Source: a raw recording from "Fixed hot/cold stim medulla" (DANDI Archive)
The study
The authors image live larval zebrafish by two-photon microscopy while the water flowing past them is warmed and cooled, to ask how neurons of the medulla represent hot and cold stimuli.

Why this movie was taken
It is one of many. Optical planes through the hindbrain were recorded one after another, each during its own run of the same sequence of about 18 min. This is plane index 11 of fish 95 (6 days post fertilisation, nac -/-; Elavl3-H2B:GCaMP6s), aimed at the medulla; neighbouring regions may be in the field. The indicator sits in neuronal nuclei: each small spot is a nucleus, brighter when its neuron is active. One grey panel, 171 frames of 6.3 s averages, 0-1068 s, 0.893 µm per pixel. Approximate temperatures: 24.7 °C at start; 18.8 at 78 s; 25.0 at 106 s; 30.2 at 163 s; 32.9 at 216 s; slow drift to 32.0 by 315 s; 18.9 at 415 s; 24.8 at 543 s; 31.9 from 660 to 731 s; 25.5 at 812 s; 18.6 at 925 s; 28.1 at 1010 s; 25.3 at 1052 s; 29.0 at the end. Averaging hides fast events; smoothed, fixed contrast, no motion or bleaching correction. Speckle is photon noise; focus may drift; orientation may be rotated or mirrored.

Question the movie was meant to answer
Does nuclear calcium signal in this plane change with water temperature, and if so where and when?

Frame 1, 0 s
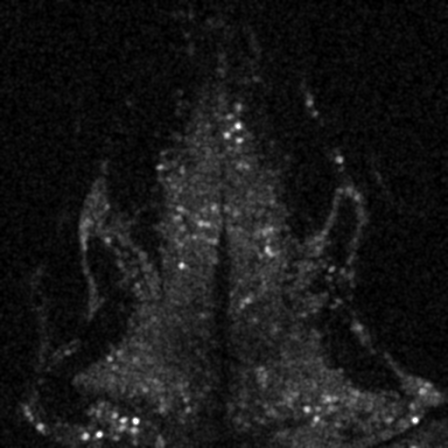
This is the hindbrain of a living 6-day zebrafish larva, narrowing toward what is probably the spinal cord and widening at the opposite, presumably rostral end toward the cerebellar region. A dark midline cleft, probably ventricle or cell-poor midline tissue, separates the two halves. The thin curved walls flanking the brain probably belong to the ears and surrounding tissue.

From other work, temperature-sensitive trigeminal and spinal sensory neurons carry heat and cold signals into the brain, and hindbrain circuits transform them into responses to level or change, feeding swimming and turning commands. Spiking opens voltage-gated calcium channels, and the calcium that reaches the nucleus brightens H2B-GCaMP6s. This nuclear signal rises and decays over seconds, so it reports sustained activity better than single spikes. Repeated cooling and warming will test which neurons follow cold, heat or the change itself.

At 24.7 °C, before the first cooling, most nuclei in the medulla are uniformly dim. A few stand out: a small cluster near the midline in the narrow caudal part, scattered cells on both sides of the cleft, and groups at the lateral margins of the wide end. These neurons may be active at baseline, but high indicator expression or unhealthy cells would look the same; only changes over time can separate these.

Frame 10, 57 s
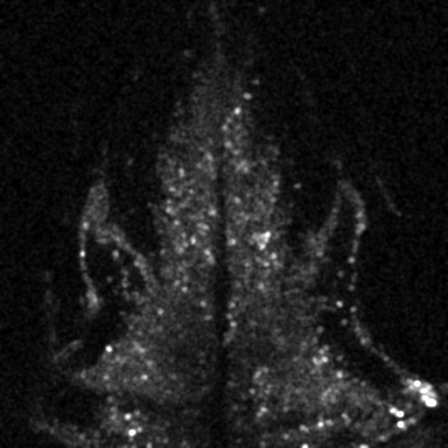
Neurons on both sides of the medulla become more active as the water cools from 31 s onward, reaching about 21 °C by 57 s on the way to the 18.8 °C low. From about 44 s, and most clearly by 57 s, many previously dim nuclei brighten along both flanks of the midline cleft. A small cluster near the lateral edge of the wide rostral end emerges at 38 s and strengthens, while more nuclei light up in the bright group farther out at that corner.

Cold-sensitive afferents could be driving these cells, responding to either low temperature or the fall itself; one ramp cannot separate these. Swimming-related or spontaneous activity is also possible. Cooling can slightly alter GCaMP fluorescence directly, and the ear-region walls brighten along with the brain, by a fifth to a third, so they give no stable reference; the patchy recruitment of single nuclei is the better sign of neural activity.

Correction: tissue outlines and bright nuclei differ abruptly by 13 s, so the focal plane probably shifted, making the first frame a poor baseline for individual cells.

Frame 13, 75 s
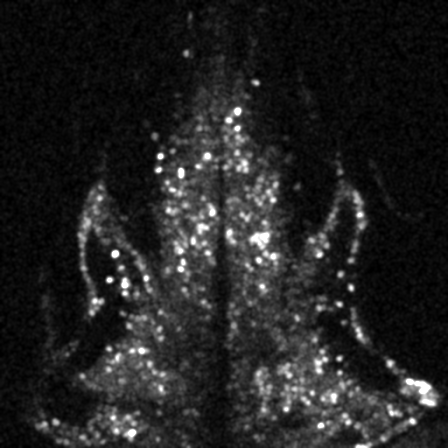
Neurons on both sides of the medulla become still more active as the water approaches its 18.8 °C low. Between 57 and 69 s, still-recognisable nuclei brighten gradually beside the cleft, in the caudal midline row and in the rostral fields. The compact cluster on one flank also strengthens. This build-up fits continuing cold drive plus slow nuclear calcium accumulation, but still cannot separate low temperature from falling temperature.

The larger rise at 75 s looks like the same process continuing. The cell pattern barely changes from the previous average, nuclei strengthen where they are, almost none fade, and the bright rostral-lateral corner holds its signal, so little of it needs a different plane. The spots inside one ear outline brighten from 69 s and three or four of them are intense by 75 s. They may be sensory ganglion neurons of the ear, but their identity is unproven and they could be answering cold, movement or vibration.

The ear-region walls brighten too, by about a third between 69 and 75 s in one of them, so a part that is optical or a direct effect of cold on GCaMP cannot be excluded.

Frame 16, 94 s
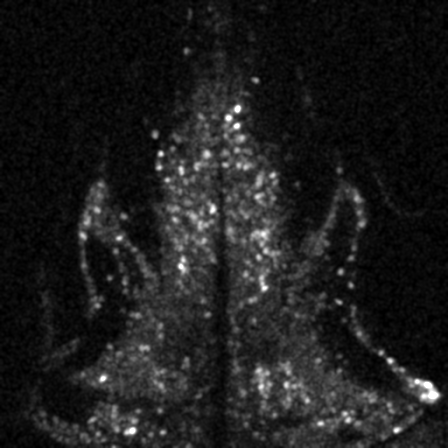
Many medullary neurons reach their strongest signal at 82 s, just after the 18.8 °C low, then lose their cold-associated activity as the water rewarms to about 22 °C. The delay of one average fits slow nuclear calcium. Nuclei on both sides of the cleft begin to dim by 88 s and are clearly weaker by 94 s. The compact cluster on one flank fades while keeping its recognisable shape, as expected if cold drive falls and nuclear calcium is slowly cleared. Dimming while the water is still cooler than at the start hints that some cells follow the fall in temperature more than cold itself.

Decline is uneven: the caudal midline trio and a pair beside the cleft hold their signal better, perhaps through ongoing firing or high indicator expression. The presumed ganglion cells fade in place over 88-94 s. Focus complicates the later reading, because the ear-region walls change outline and dim too, and a chain of nuclei stands out on one rostral flank. Warming may also directly reduce GCaMP fluorescence, so only some of the loss is securely neural.

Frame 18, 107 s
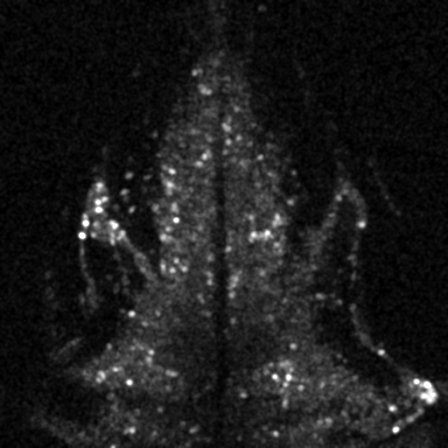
The larva's hindbrain has probably moved through the imaging plane as the water returned to about 25 °C, so most of this change reads as different neurons coming into view rather than neurons switching on or off. At 101 s nuclei across the medulla look smeared, as if one average had blended two depths. By 107 s the caudal midline trio is gone, and a column of nuclei along one flank and a short row on the other stand out, while the ear wall on one side changes along with the brain. Swimming attempts or thermal expansion of the preparation could cause this.

Fading of cold-driven activity may continue underneath, since the medulla looks sparser overall, but cells cannot be matched well enough to show it. The newly visible flank neurons could also be early warming responders; the next ramp can test that if the plane holds.

Bright nuclei now line the caudal part of one ear outline and a few sit in the gap between it and the brain. They are different cells from the presumed ganglion neurons that lit up inside that outline during cooling, which stay dark here, so they say nothing about whether that earlier brightening was focus or cold.

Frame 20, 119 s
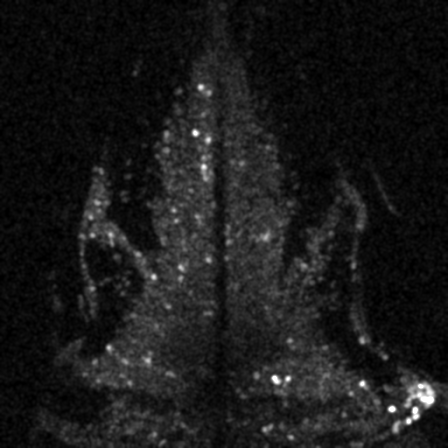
The hindbrain probably keeps shifting through the imaging plane while the water eases from about 25.0 to 24.5 °C, so there is no warming response to assign in this interval. With temperature almost constant, the changes are better explained by movement, or by slow decay of the earlier cold-evoked calcium. The flank column persists at 113 s, with extra bright nuclei at its caudal end, but is mostly gone by 119 s, when a row of nuclei appears beside the cleft on that same side. The ear wall changes shape and the cells in the gap between ear and brain fade in the same step, as expected if different cells moved into focus. The row on the opposite flank blurs into a faint patch, which fits defocus, perhaps with some loss of activity.

The medulla looks quieter, especially in that opposite half. Fading calcium or a slight roll of the brain could contribute; direct dimming of GCaMP by warmth could not, because the water is no warmer than at the start. A bright pair in the wide rostral field remains recognisable throughout, through sustained firing or high expression.

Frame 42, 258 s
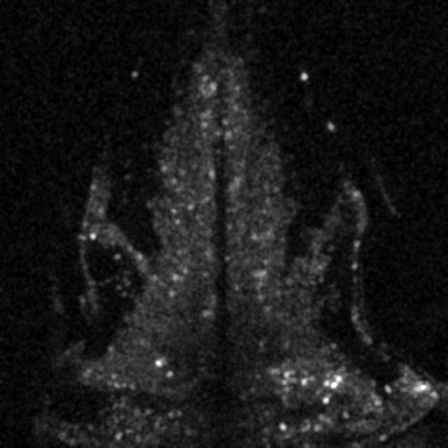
Neurons on both sides of the medulla brighten together, each time for a single average, at 157 and 207 s, while the water is on its two warming ramps (to 30.2 °C by 163 s, and after a dip to 28.5 °C, to 32.9 °C by 216 s). The timing would suit a heat-evoked burst or swimming attempt, but the pattern of cells changes sharply in those same steps and the ear outline changes, so tissue movement explains at least part of it, and nothing stays bright afterwards.

Between these events few nuclei stand out at 144 s and more appear beside the cleft by 188 s, but isolated cells appear outside the brain from about 176 s, so new cells had moved into focus.

From 214 s the ear wall holds its shape better. A small mid-medullary group stays visible through 258 s, while a one-sided rostral cluster, possibly cerebellar, brightens between 232 and 258 s. The water is near 33 °C and no longer warming, so sustained warmth, slow integration or motor activity fits better than rising temperature. The bright lateral corner flickers without following the ramp.

Correction: bright nuclei return in the quieter half despite greater heat, so warmth does not simply dim GCaMP across the field.

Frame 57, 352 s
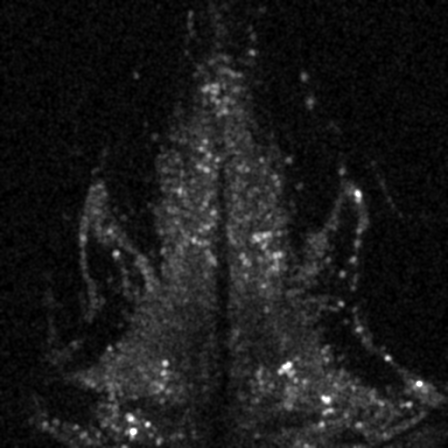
Neurons on both sides of the medulla do not hold a steady level on the hot plateau: the whole medulla is bright at 276 s, about a fifth dimmer at 283 s, bright again at 289 s and dim at 295 s, then varies less through 320 s, although the water only drifts from near 33 to just over 31 °C. Alternate averages resemble each other more than their neighbours do, and cells outside the brain brighten and fade in step, so the tissue was probably moving between two positions, perhaps with swimming attempts, rather than following temperature. A short row in one flank stays bright throughout, through sustained firing or high expression.

Cooling starts at 315 s. A group beside the cleft emerges by 339 s and a rostral group on the opposite side from the earlier cluster strengthens through 352 s, with the water at about 27 °C. These could be early cooling responders, but the ear walls change again and new cells appear around the caudal brain, so a plane shift is equally likely.

Correction: the brightest cells of the rostral cluster seen at 258 s dimmed by 276 s with heat nearly unchanged, although that field's overall signal held, which weakens the sustained-warmth reading.

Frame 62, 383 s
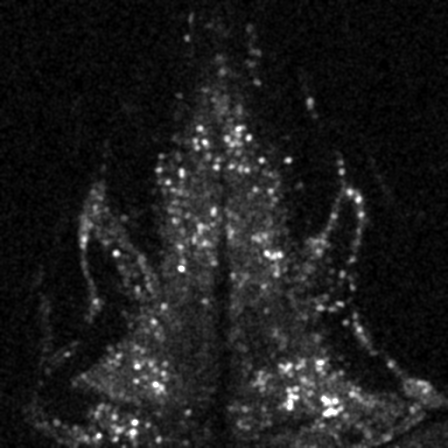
Neurons in both halves of the medulla and in the rostral fields, possibly cerebellar, become more active as the water cools toward 18.9 °C, repeating the bilateral build-up of the first cooling. A flank group strengthens by 358 s and persists. A single nucleus in the opposite half stands out from 371 s, and the rostral groups on both sides gain bright cells steadily through 383 s. This gradual, lasting rise fits sustained afferent drive and nuclear calcium accumulation. It begins at about 26 °C and is strong by 23 °C, well before the low, so falling temperature may drive some cells more than cold itself.

In the medulla, background between bright nuclei does not rise with them, arguing against a purely uniform temperature effect on GCaMP. In the rostral fields the background does climb, which could be many weakly active cells, out-of-focus signal or some direct effect of cold. Paired caudal groups emerging by 377–383 s are less secure: the previous caudal midline group fades and one ear wall turns beaded, suggesting slow focus drift.

Correction: persistence of the rostral and flank groups now makes cooling likelier than a plane shift alone for their rise at 352 s.

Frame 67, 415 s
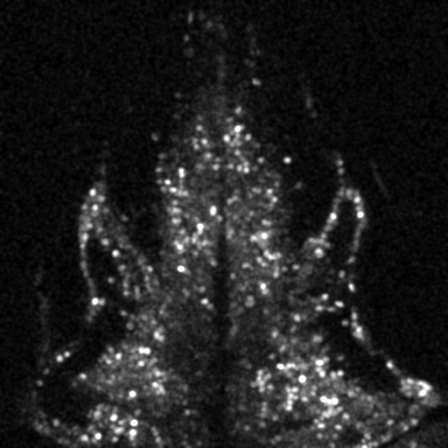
Neurons in both halves of the medulla, and more broadly in the rostral fields, probably remain active and recruit neighbours as the water reaches its second low of 18.9 °C. A nucleus in one flank and another close to the cleft in the opposite half both strengthen by 408–415 s while adjacent landmark cells hold position, making them better candidates for cold-driven calcium accumulation than cells that appear suddenly. The single nucleus noted earlier stays bright throughout, so it gives no sign of tracking the later fall.

Responses are not uniform: the paired caudal groups persist but soften, and a bright flank trio weakens despite deepening cold. Adaptation or sensitivity to falling temperature could explain this, but so could slow defocus. From 402 s the rostral fields swap some bright cells for others, while the ear wall on one side gains beaded nuclei, so part of the apparent recruitment is probably axial drift, perhaps with some direct brightening of GCaMP by cold.

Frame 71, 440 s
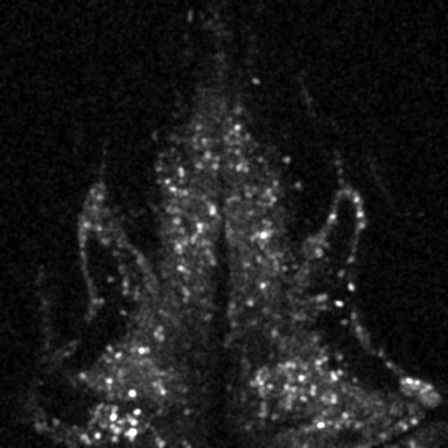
Many neurons in both halves of the medulla lose activity although the water stays cold: cooling ends at 415 s and temperature then holds at about 18.8 °C. By 440 s the medullary signal has dropped by about a fifth, and more than half of the nuclei that were bright at the low have lost at least a quarter of their brightness. A short row in one flank and a nucleus beside the cleft in the opposite half fade by 427 s; other recognisable cells dim more slowly. Because cold persists, removal of the cold stimulus cannot explain the loss, nor can a direct effect of rewarming on GCaMP. It fits neurons driven by falling temperature, or adapting to cold, with nuclear calcium clearing over seconds.

Some cells hold: a bright flank nucleus stays strong while its neighbours fade, and one far-rostral group remains bright, which would fit sustained cold drive, ongoing firing or high expression.

Drift still contributes. One ear wall loses its beaded nuclei while the other keeps its shape, suggesting a slight tilt, so the fading is most convincing where neighbouring landmark cells persist.

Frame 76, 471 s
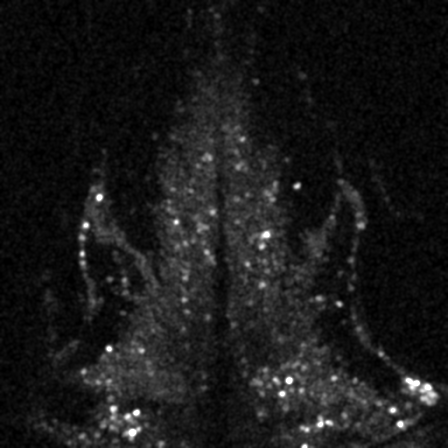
Neurons in both halves of the medulla continue to lose activity while the water is held steady near 18.6 °C. The dense caudal groups and many cells beside the cleft fade stepwise through 446-459 s, and the field stays sparse to 471 s. By then the medulla is about a third dimmer than at the low, without any rewarming. The loss spans tens of seconds, so firing probably tapers off as neurons adapt, or as the memory of the falling ramp decays, with nuclear calcium clearing behind it.

A few cells go against this trend. The flank nucleus noted earlier stays strong and a neighbour beside it gains signal, while two nuclei in the rostral field on that side stand out from 452 s and persist. They could be the sustained cold responders in this plane or fire independently of temperature, but the rostral pair appears abruptly, which also fits cells entering focus.

Slow tilt remains a serious alternative: one ear wall gains beaded nuclei as the other loses them, and the overall pattern has drifted well away from that at the low.

Correction: the far-rostral group thins while the water is still cold, weakening the sustained-cold reading for those cells.

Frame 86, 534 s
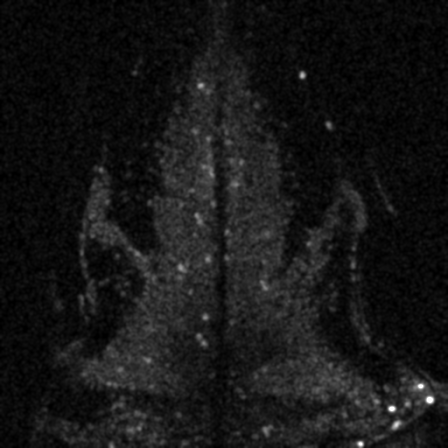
Neurons on both sides of the medulla hold a steady pattern through 503 s while the water stays near 18.5 °C, so this residual pattern is what is left after the response to cooling has run down. The strong flank nucleus, its neighbours and the rostral pair remain recognisable, and could be sustained cold responders. The presumed ganglion cells inside one ear outline brighten at 484-496 s and fade by 515 s. The rest of the plane stays stable, so this is probably a brief sensory burst rather than focus, and it comes with no temperature change, which suits movement or vibration as a cause.

Rewarming starts at 499 s and reaches about 23.5 °C by 534 s. The flank nucleus weakens from 515 s, then it and the rostral groups are lost by 534 s. Waning cold drive may contribute, and the first dimming comes on a nearly steady plane, but the ear wall loses its bright nuclei and isolated cells appear outside the brain in the same period, so most of the final loss is probably a plane shift. A small group beside the cleft, toward the rostral end, is visible from about 484 s and survives the shift, so it predates the warming.

Correction: the rostral pair persists on the cold plateau and fades with rewarming, which makes sustained cold drive at least as likely as independent firing.

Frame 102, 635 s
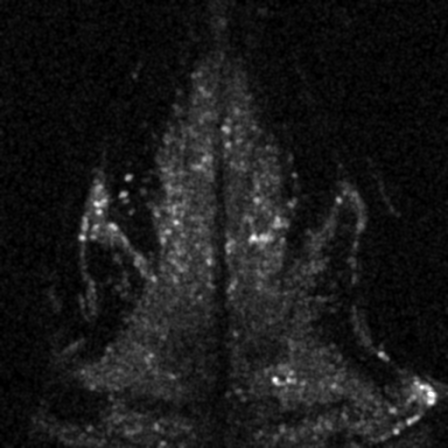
Neurons in one flank of the medulla slowly gain signal while the water is held near 25 °C, so heat is not what recruits them. Their compact group is faint at 547 s, clearer by 584-597 s, steady through 603-628 s and strongest at 635 s. Only that last step falls in the warming that starts at 629 s, and the water is then just 26 °C. The slow rise could be spontaneous activity, recovery after the long cold, or gradual drift of these cells into focus; the final jump comes with a general brightening of the tissue and is at least partly refocusing.

A pair beside the cleft behaves differently, staying bright from 547 to about 597 s and fading by 603 s with no temperature change. It may be spontaneously active, but the plane shifts in that same period. A rostral cluster, possibly cerebellar, appears only at 635 s and remains unproven.

The medulla-wide brightening at 553, 584 and 635 s lasts one average each and is mostly not a heat response, since the first two come in steady water. Nuclei at one ear wall and a few cells in the gap between that ear and the brain change with it. The larva's brain is probably moving back and forth through the plane, perhaps with swimming attempts.

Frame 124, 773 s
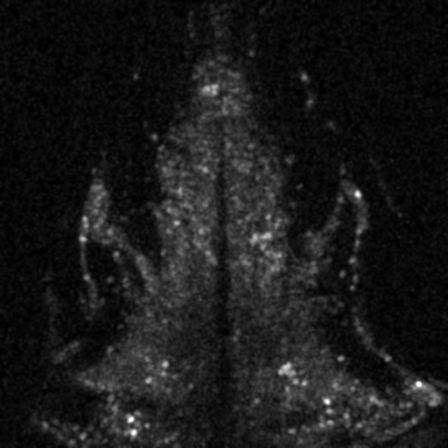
Neurons in the flank group that strengthened at 25 °C do not keep their signal through the warming and the 31.9 °C plateau. The group fades by 641 s, is largely lost by 660 s, stays weak through 704 s, recovers from 729 s and is clear again by 741-773 s, as the water cools from the plateau toward the high 20s. If these are the same cells, heat may suppress them or cooling recruit them. However, the ear wall changes with the first loss, and the opposite ear wall gains beaded nuclei around the return, so focus could explain both.

Caudal midline neurons brighten together at 672-678 s and are gone by 704 s at steady temperature, which fits a brief motor-related burst or a momentary shift of the brain.

Neurons across one rostral field, possibly cerebellar, increase from 697 to 729 s and stay bright through 773 s. This begins before cooling starts at 731 s, so it is not cold drive. The same few nuclei were bright at 258 s, also on a hot plateau, so a delayed response to sustained warmth is possible; but the surrounding tissue returns to nearly the same plane at both times, so the cells may simply be back in focus.

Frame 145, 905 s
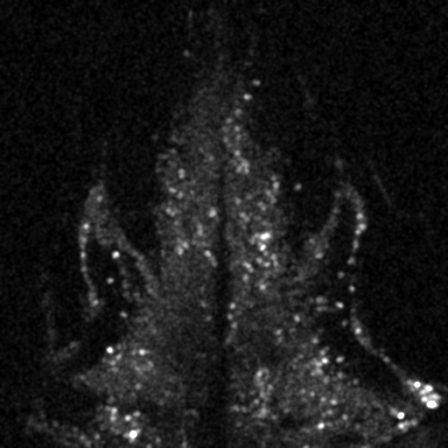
Neurons in both halves of the medulla become active in two waves that follow the two steep parts of the third cooling, though part of each wave is focus. Many nuclei brighten by 792-817 s as the water falls from 31.9 to 25.5 °C. The field quiets through 842-861 s, when temperature only drifts to about 24.2 °C. Cells beside the cleft, in the flanks and in the rostral fields return from 880 s, after steep cooling resumes at 871 s, and are strong by 905 s at about 21 °C. A gap during slow drift, although the water is cooler than in the first wave, favours neurons sensitive to the rate of cooling or adapting to a held temperature; a plane shift around 854 s adds to the dimming.

The flank group stays recognisable throughout, weakening to two or three cells at 861-880 s before recovering, so its late rise is the best candidate for cold drive. The rostral-lateral corner gains bright cells from 861 s while the medulla is still quiet; these may be sensory neurons, but they could be entering focus. Tilt is evident caudally, where the midline cells vanish and a one-sided chain appears at 905 s.

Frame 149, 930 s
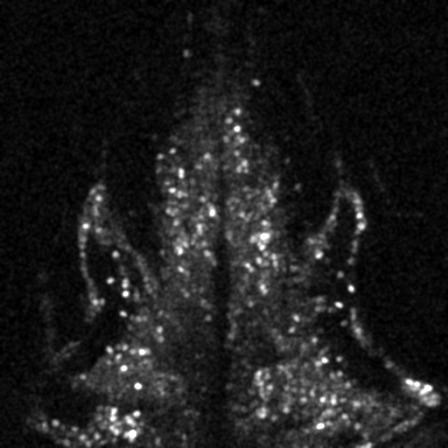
Neurons in both halves of the medulla become more active as the water reaches its third low of 18.6 °C at 925 s, and the plane is steady enough to follow many of them. A nucleus beside the cleft and groups in the flank on that side strengthen in place through 930 s, narrowing the earlier imbalance between the halves. The opposite flank group stays bright. This third bilateral build-up fits sustained cold drive, with nuclear calcium still accumulating around the low, although falling temperature remains a possible trigger.

One rostral nucleus, faint at 905 s, is bright by 917 s and stays so, and both rostral fields gain cells. The presumed ganglion neurons inside one ear outline brighten together at 924-930 s, as they did near the first low; with the plane steady this is probably activity, driven by cold or by movement. Slow drift still contributes: midline nuclei fade and that ear's wall becomes more beaded. Cold may also brighten GCaMP slightly.

Correction: part of the caudal chain persists and strengthens in place, so activity, as well as tilt, may explain it.

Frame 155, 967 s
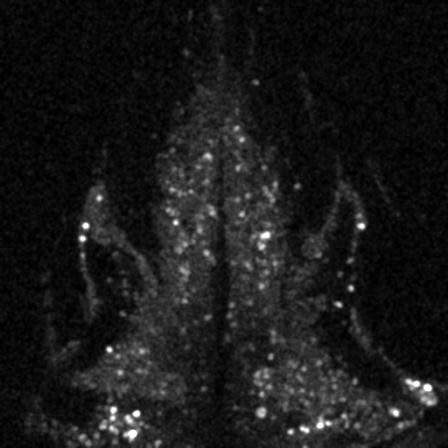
Many neurons in both halves of the medulla lose activity after the third low although the water stays cold, held near 18.3 °C. The nucleus beside the cleft and its flank groups fade gradually from 936 s while still recognisable in place, and the caudal chain loses its end cells last. By 967 s the medulla is about a fifth dimmer than at 930 s, and half or more of its brightest nuclei have lost at least a quarter of their brightness. As after the second low, the decline comes without rewarming, so it points to adaptation, or to neurons driven by the fall in temperature, with nuclear calcium clearing over tens of seconds.

Neurons differ in timing. The rostral nucleus that joined near the low is lost by about 955 s. The rostral field on the opposite side gains bright cells at 942-949 s, then dims by 967 s, a late response in constant cold. A lateral nucleus there appears at 949 s and persists, and a row at its far-rostral edge becomes clear late, but one ear wall changes, so drift contributes. The presumed ganglion cells fade by 942 s, flicker at 955 s and are dark again by 967 s.

The opposite flank group's core stays bright throughout the cold hold, so it could be sustained by cold, by ongoing firing or by high expression.

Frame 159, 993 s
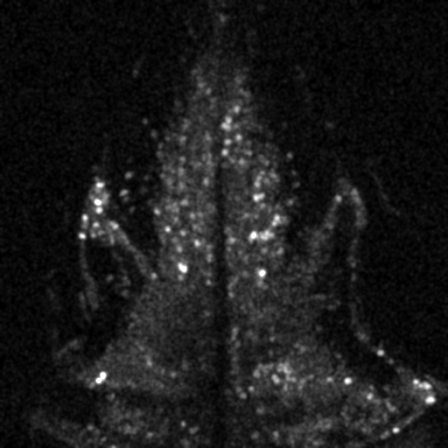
The presumed ganglion neurons inside one ear outline fire a brief burst just as the water begins to warm, while it is still below 19.5 °C. Three or four of them brighten sharply together at 974 s while the ear wall and neighbouring brain nuclei hold their pattern, then fade through 980-993 s, as nuclear calcium clearance would predict. The same cells were bright near the first and third lows and briefly in constant cold around 490 s, so warming is not required. A sensory response to movement or vibration fits at least as well, since the brain blurs at 986 s.

A caudal row beside the cleft emerges on one side at 974 s, before that shift, and strengthens through 993 s as the water climbs to about 23 °C, making it a candidate for warming activity. A roughly mirror-image pair of mid-medullary nuclei is bright by 993 s, possibly matching neurons driven together. Refocusing contributes strongly by then: one ear wall gains nuclei, the other loses them and the far-rostral groups vanish. The opposite flank group stays bright, though its cells rearrange.

Correction: this burst on a steady plane, like the others, shows that these cells' appearances need not be focus.

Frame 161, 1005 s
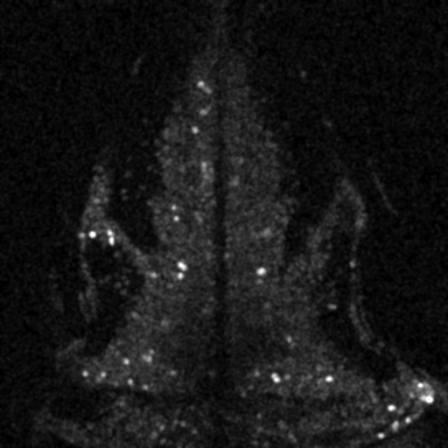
The hindbrain probably tilts or sinks through the imaging plane again as the water warms through the mid-20s, so the sudden quiet in the medulla cannot be read as heat silencing neurons. By 999 s the caudal row beside the cleft and many flank nuclei are dim. By 1005 s almost all are gone, while a new caudal chain stands out on the other side of the cleft. The beaded nuclei along one ear wall and the cells in the gap between it and the brain fade in step; the presumed ganglion cells inside that ear outline had already gone dark by 993 s. Waning activity and direct dimming of GCaMP by warmth may add to the loss.

The mirror-image pair stays bright throughout, and a neighbour beside one of them strengthens at both steps. Sustained firing, high expression or nuclei deep enough to span the shift could explain this. In the rostral fields, scattered nuclei brighten from 999 s on one side, possibly with warming, while the other field thins to a few cells.

Correction: the caudal row's rapid loss during continued warming weakens it as a sustained warming responder.

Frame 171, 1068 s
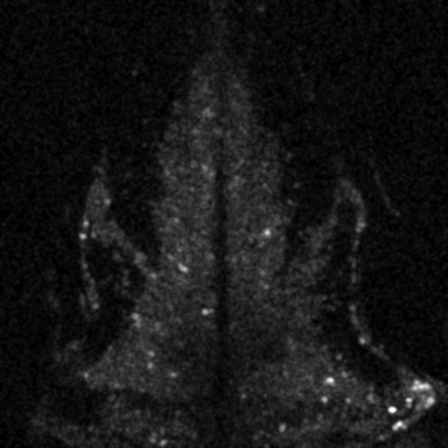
Neurons in the medulla show no clear bilateral wave as the water cools only from about 28 to 25 °C, then warms to 29 °C. This mild dip may be too small to recruit the cells seen near the deep lows, but the brain also keeps shifting through the plane. Ear-wall and rostral-field cells fade together by 1018 s, and some rostral cells return by 1037-1049 s.

A small flank group toward the rostral end is faintly visible from 1024 s and stands out at 1049 s, near the 25.3 °C dip, weakens by 1055 s and is gone by 1068 s. This could be a brief cooling response, but a neighbouring bright group vanishes as it appears, so refocusing is equally likely. One caudal nucleus is bright from about 1011 s, dips at 1024 s and is strongest at 1037-1049 s before fading, with the same ambiguity.

Across the run, bilateral build-up towards the three deep lows is the best evidence for temperature-linked activity. After the second and third lows the signal declines while the water stays cold. One rostral cluster reappears on both hot plateaus, but together with its imaging plane, so no heat response is secure.

Correction: one member of the mirror-image pair is lost by 1024 s while the other rebrightens at 1030-1037 s, weakening the idea that they are driven together.

